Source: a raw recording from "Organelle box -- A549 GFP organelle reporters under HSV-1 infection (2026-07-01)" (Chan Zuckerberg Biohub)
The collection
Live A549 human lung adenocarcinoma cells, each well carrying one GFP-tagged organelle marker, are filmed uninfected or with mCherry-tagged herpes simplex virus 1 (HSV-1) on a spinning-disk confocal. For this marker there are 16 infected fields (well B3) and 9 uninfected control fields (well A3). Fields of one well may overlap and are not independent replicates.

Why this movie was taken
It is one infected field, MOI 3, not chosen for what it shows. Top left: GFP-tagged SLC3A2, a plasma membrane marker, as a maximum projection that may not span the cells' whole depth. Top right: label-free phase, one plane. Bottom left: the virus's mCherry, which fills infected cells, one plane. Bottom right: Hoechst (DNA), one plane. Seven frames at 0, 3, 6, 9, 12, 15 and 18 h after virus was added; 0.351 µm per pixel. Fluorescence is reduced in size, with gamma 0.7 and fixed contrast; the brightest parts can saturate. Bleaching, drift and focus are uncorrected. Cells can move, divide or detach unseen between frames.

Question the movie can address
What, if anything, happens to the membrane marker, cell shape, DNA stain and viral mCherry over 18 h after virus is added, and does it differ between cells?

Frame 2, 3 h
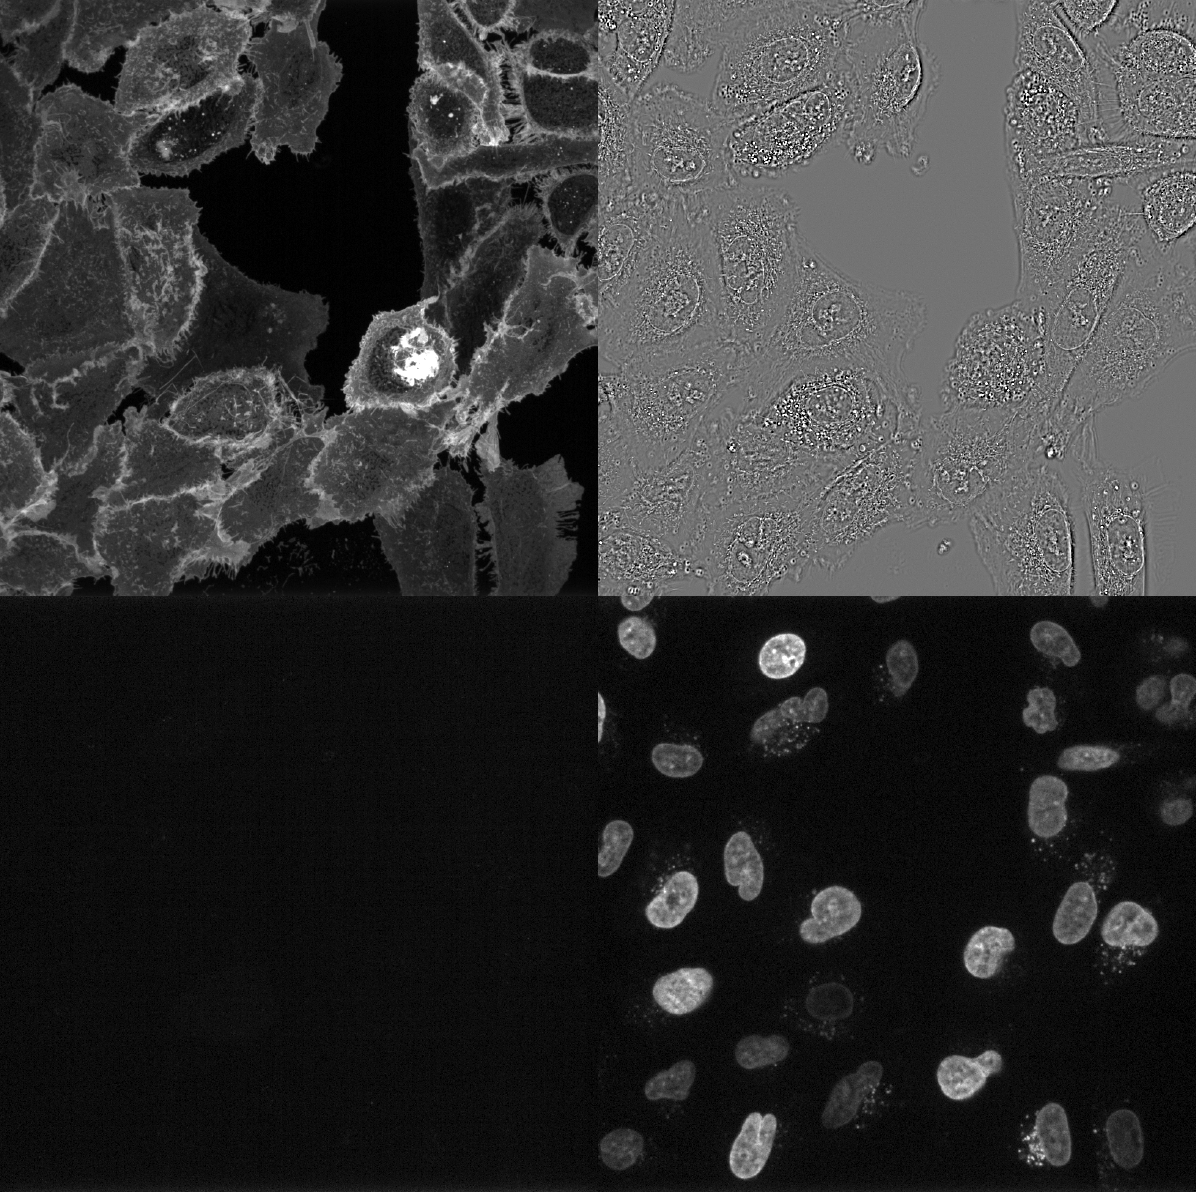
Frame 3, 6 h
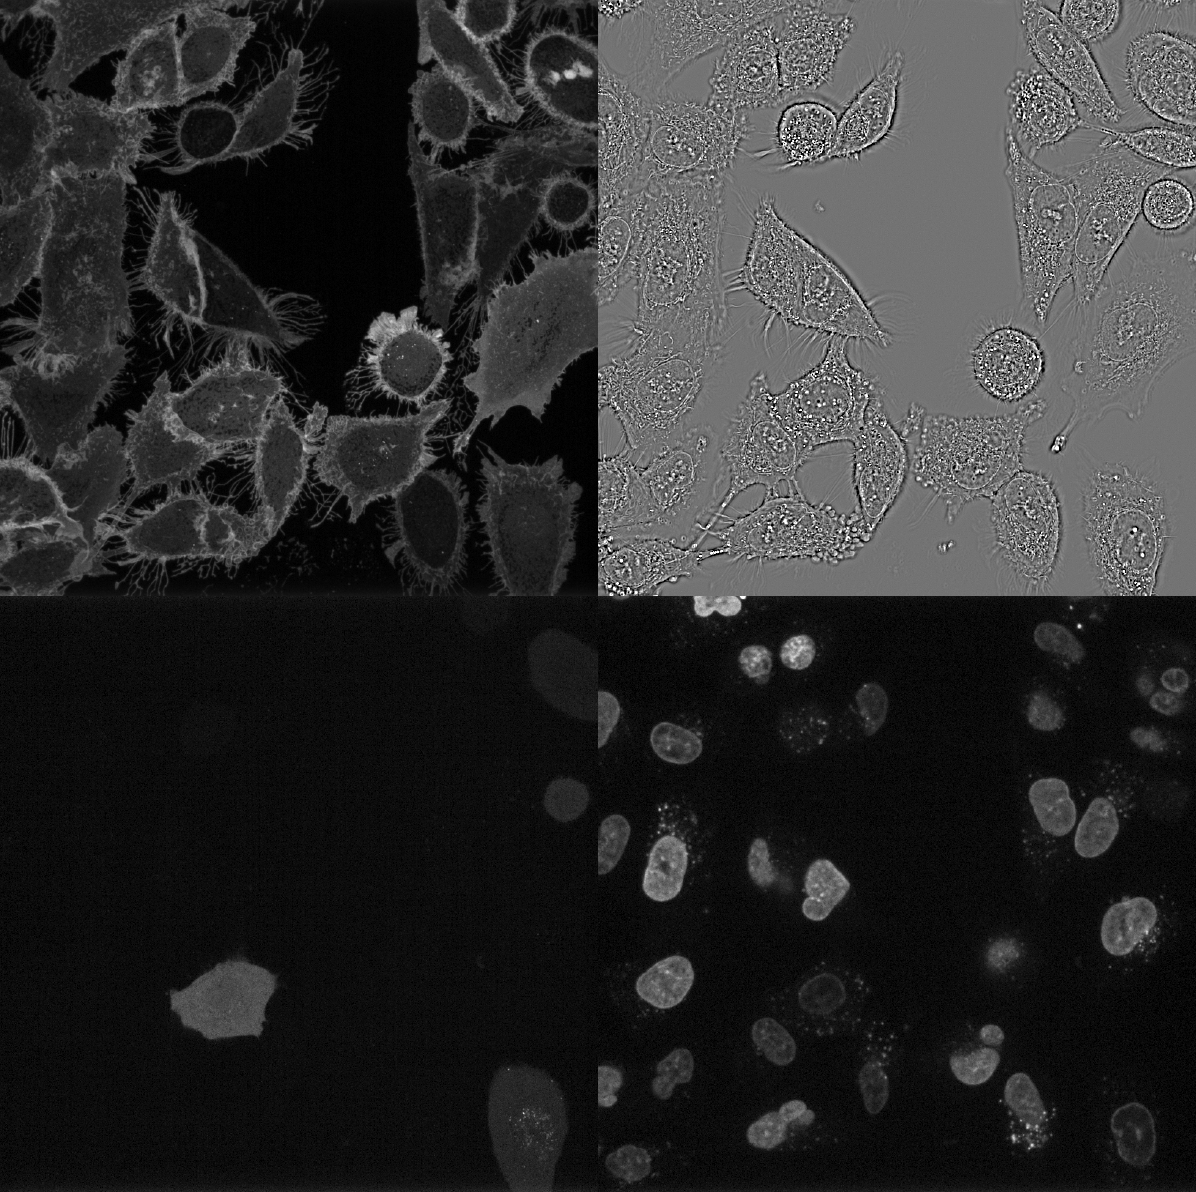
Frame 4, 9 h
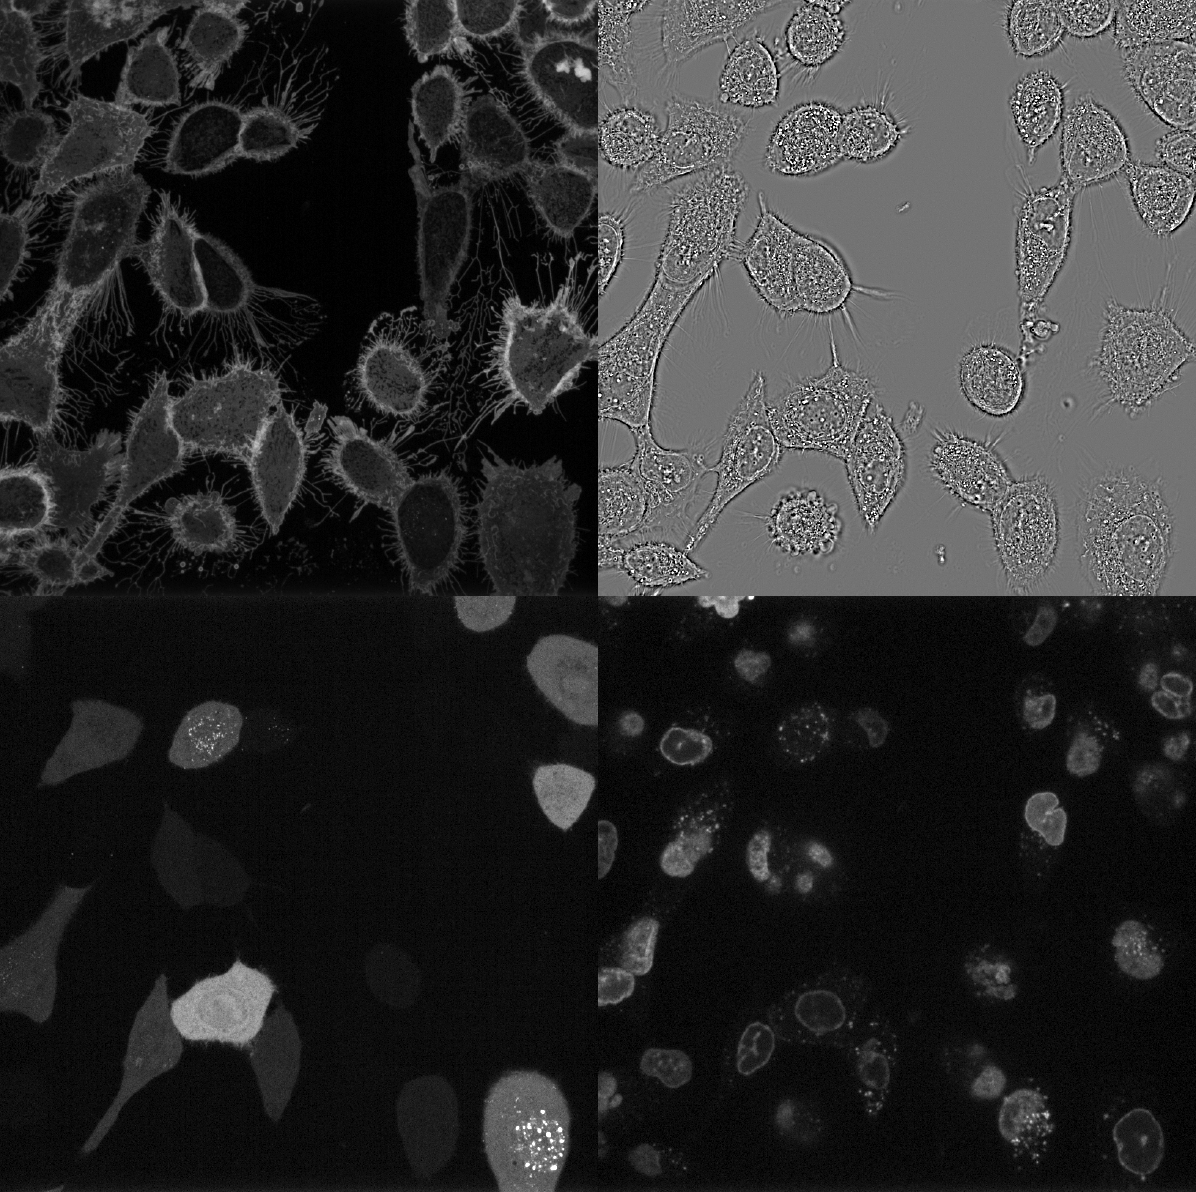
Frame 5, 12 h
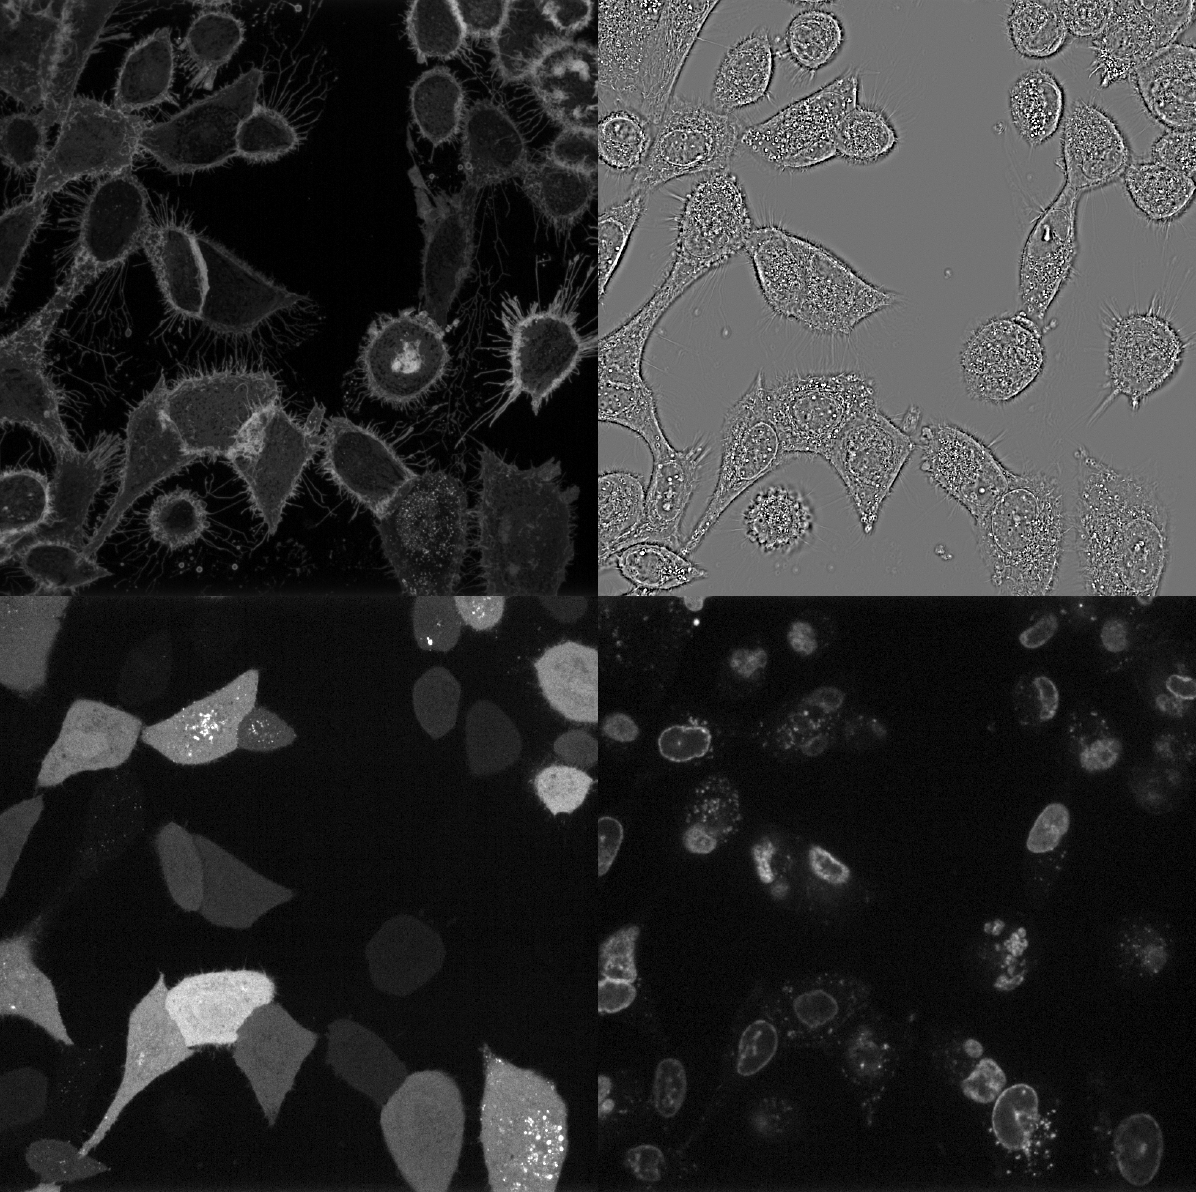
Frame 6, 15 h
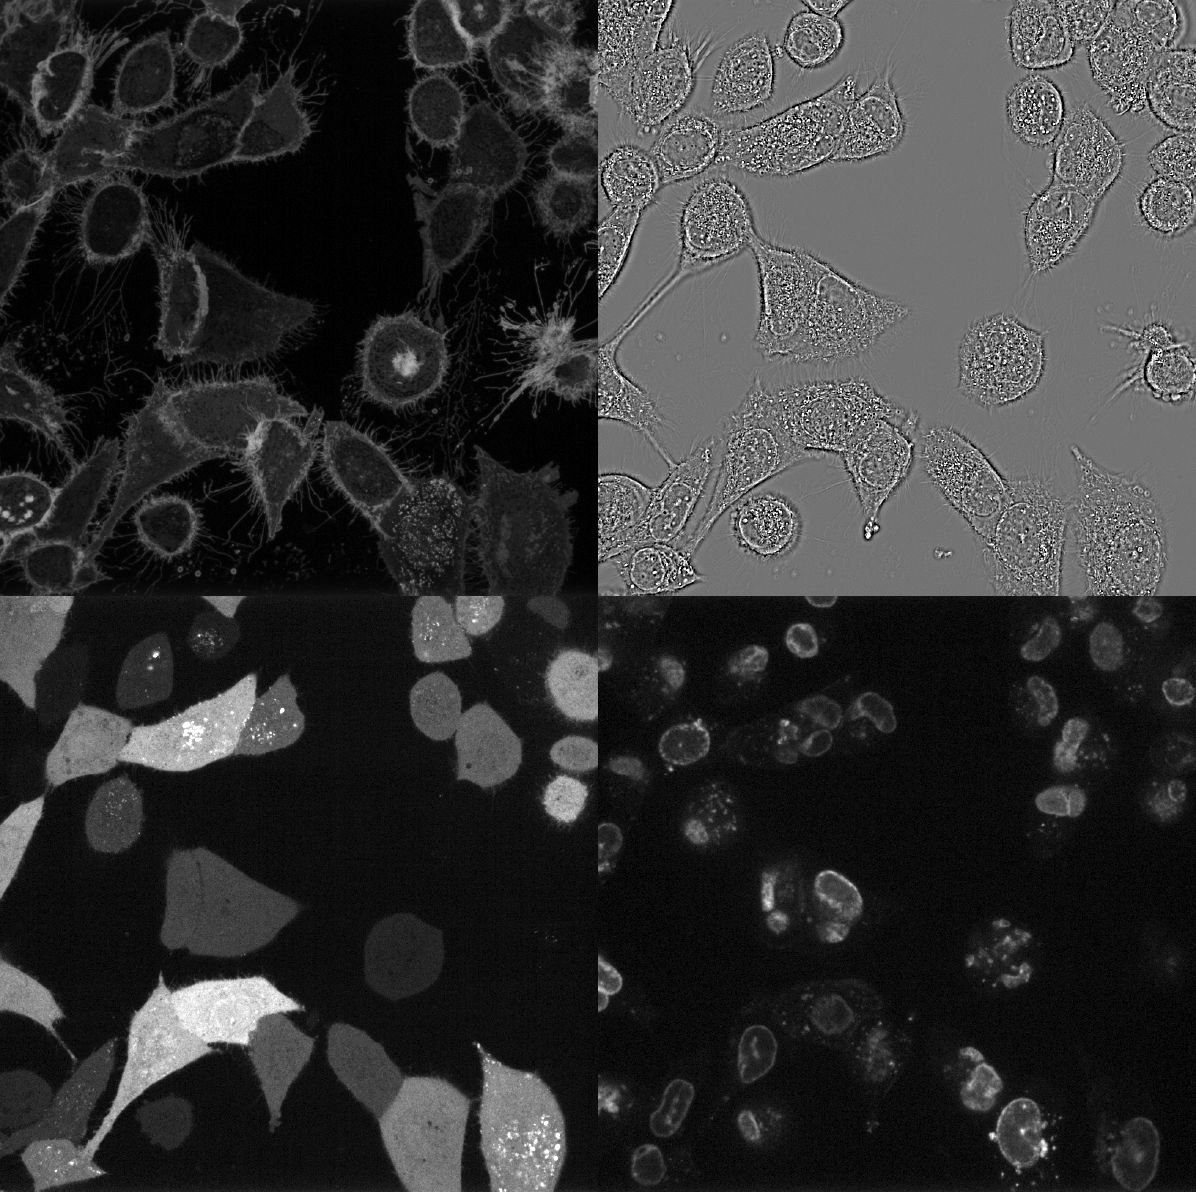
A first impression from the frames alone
Internal SLC3A2 mass disappears and returns as the nucleus breaks into clumps, a sequence resembling failed mitosis in an infected cell. Frames: a dense juxtanuclear SLC3A2 mass at 3 h is not visible at 6 h, when the cell has rounded and its Hoechst is dim. The DNA is patchy at 9 h. By 12 h the mass is back and the DNA is in several bright lobes, which are separate globules by 18 h. The cell stays attached and widens while weak mCherry rises. Established: Golgi membranes disperse in mitosis and regather afterwards, and HSV-1 ICP0 can degrade centromere proteins and stall infected cells in mitosis. Inference: the cell entered mitosis near 6 h, failed to segregate its chromosomes and slipped out with many small nuclei while its Golgi reassembled. This would join two events the notes treat separately, the mass's absence and the DNA clumps. Apoptosis fits the widening and rising reporter less well. An uninfected field also has a rounded cell with scattered DNA, so a viral cause is unproven.

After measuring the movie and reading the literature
One infected cell's nucleus breaks into scattered pieces
In one herpes-infected lung cell the single nucleus became about eight or nine scattered DNA pieces over 18 hours while a bright internal patch of a membrane protein vanished, returned and vanished again; failed cell division is possible, but no dividing chromosomes were seen.

The test most needed for failed mitosis came out against it: no condensed chromosomes are visible at 6 or 9 h. The target's Hoechst peak falls from 0.67 to 0.28 and 0.32, while all three control mitoses examined in A_3_4 brighten about two- to threefold. The 6 h DNA is blurred in a single plane and the field dims, so mitosis is not excluded. Lamin, phospho-H3, caspase, Golgi marker and ICP0-null tests cannot be run on these movies.

What is seen, in one cell, is this. A concave nucleus with a bright SLC3A2 mass beside it at 3 h gives way to a rounded cell without the mass at 6-9 h. By 12 h the DNA is in lobes around a returned central mass; by 18 h about nine objects are spread through the cell. The outline stays smooth and its mCherry section widens from 362 to 774 µm² between 9 and 18 h, while weak mCherry rises. The first reader missed that the mass is gone again at 18 h.

That second loss weakens the proposed link, because the mass disappears again without sign of another mitosis. The projection could produce the on-off mass: it may not span a rounded cell, and a neighbour changes optical level between 12, 15 and 18 h. Single-plane Hoechst could likewise hide condensed DNA or change how many pieces are counted. It is unlikely to create separated lobes in three successive frames. Mitosis can clear the mass: one control cell loses it at metaphase, though overlying membrane makes its return less certain.

By eye I found no second such nucleus in three other infected fields or two controls. An automatic count at a fixed threshold did not support that uniqueness: the target scored 4, and places with Hoechst spots beside intact nuclei scored 9 and 7. Fixed-window GFP counts for neighbours were also confounded by rim membrane.

Failed mitosis remains the leading account of the DNA at about 45%, for its scattered, partly hollow pieces in a cell that stays whole. Infection-driven nuclear break-up without mitosis is close behind at 35%; apoptosis 15%; added DNA 5%. Cause and mechanism are untested, and nothing here extends beyond one cell.

No paper accompanies the record. The nearest paper opened, PMC3447814, already states that ICP0 can stall mitosis and lead to division without segregation. What is left is a single uncertain live example, with internal SLC3A2 lost, regained and lost again.

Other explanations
DNA outcome (shares sum to 100% with aborted mitosis 45%):
1. Interphase nuclear lobulation and break-up with infection, no mitosis, about 35%. For: many infected nuclei become rimmed or lobed; no condensation. Against: by eye no other nucleus scatters so widely. Untested: lamin, faster sampling.
2. Apoptosis or other death, about 15%. For: fragmented DNA; peak at 18 h 0.79-0.80, above the field's 90th percentile 0.705. Against: smooth widening outline, rising reporter, some hollow pieces. Untested: caspase.
3. Fusion or engulfed DNA, about 5%. Debris touches the cell at 9 h, but its own nucleus is lost.
Mass on-off (a separate question): depth sampling or focus about 55%. For: the projection may not span the cell; a neighbour at 548,340 changes from mid-section to filopodial skirt and back at 12, 15, 18 h with its Hoechst nearly vanishing; by eye, masses come and go at 570,60 and 40,520. Bright pixels at 570,60 are 33, 91, 147, 211, 58, 0, 1 but include membrane; at 40,505 the same count (16, 151, 14, 34, 9, 41, 1) is dominated by rim and does not establish a mass cycle. Against depth alone: the mass is absent in two consecutive frames and present in the next two. Real dispersal, mitotic or virus-related, is the remainder.

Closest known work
Nearest opened: PMC3447814. It states that ICP0-induced centromere destabilisation stops kinetochore assembly, so cells expressing ICP0 before mitosis stall early and eventually divide prematurely without segregation, giving aneuploidy (citing earlier work). Same: proposed failed segregation. Left as new: only one live, uncertain sequence of nuclear break-up with SLC3A2 mass loss, return and second loss.
PMC2882321 (opened): ICP0 dismantles microtubules; discusses condensed chromosomes that fail to align. Differs: condensation is not seen here.
PMC7948757 (opened): Golgi fragmentation in HSV-1 infection, a possible cause of the 18 h loss; not about SLC3A2 or mitosis in the passages read.
PMC112980 (1999 primary source): tried, not available.
PMC8673650 (not opened; abstract): chromatin marginalised in infection.
PMC7098889, PMC6450912 (not opened; abstracts): mitotic slippage without virus.

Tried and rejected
Automatic mitosis finder: caught the control metaphase but also lobes, edge nuclei and rims; counts not used. Automatic scattered-globule count: failed as a detector, scoring the target 4 and cells with Hoechst spots 7-9. GFP p98/median: contaminated by rim, did not even show the control mass cycle cleanly; fixed-window bright counts for two neighbours also include rim. Single-slice 0 h Hoechst rank 8 of 27: no clear 4N case. Bleaching rejected for the mass: it returns at 12 h. Tracking error judged unlikely: the cell is isolated from 6 h, but 3 h gaps remain. Saturation at 0-3 h prevents comparison of mass amount.

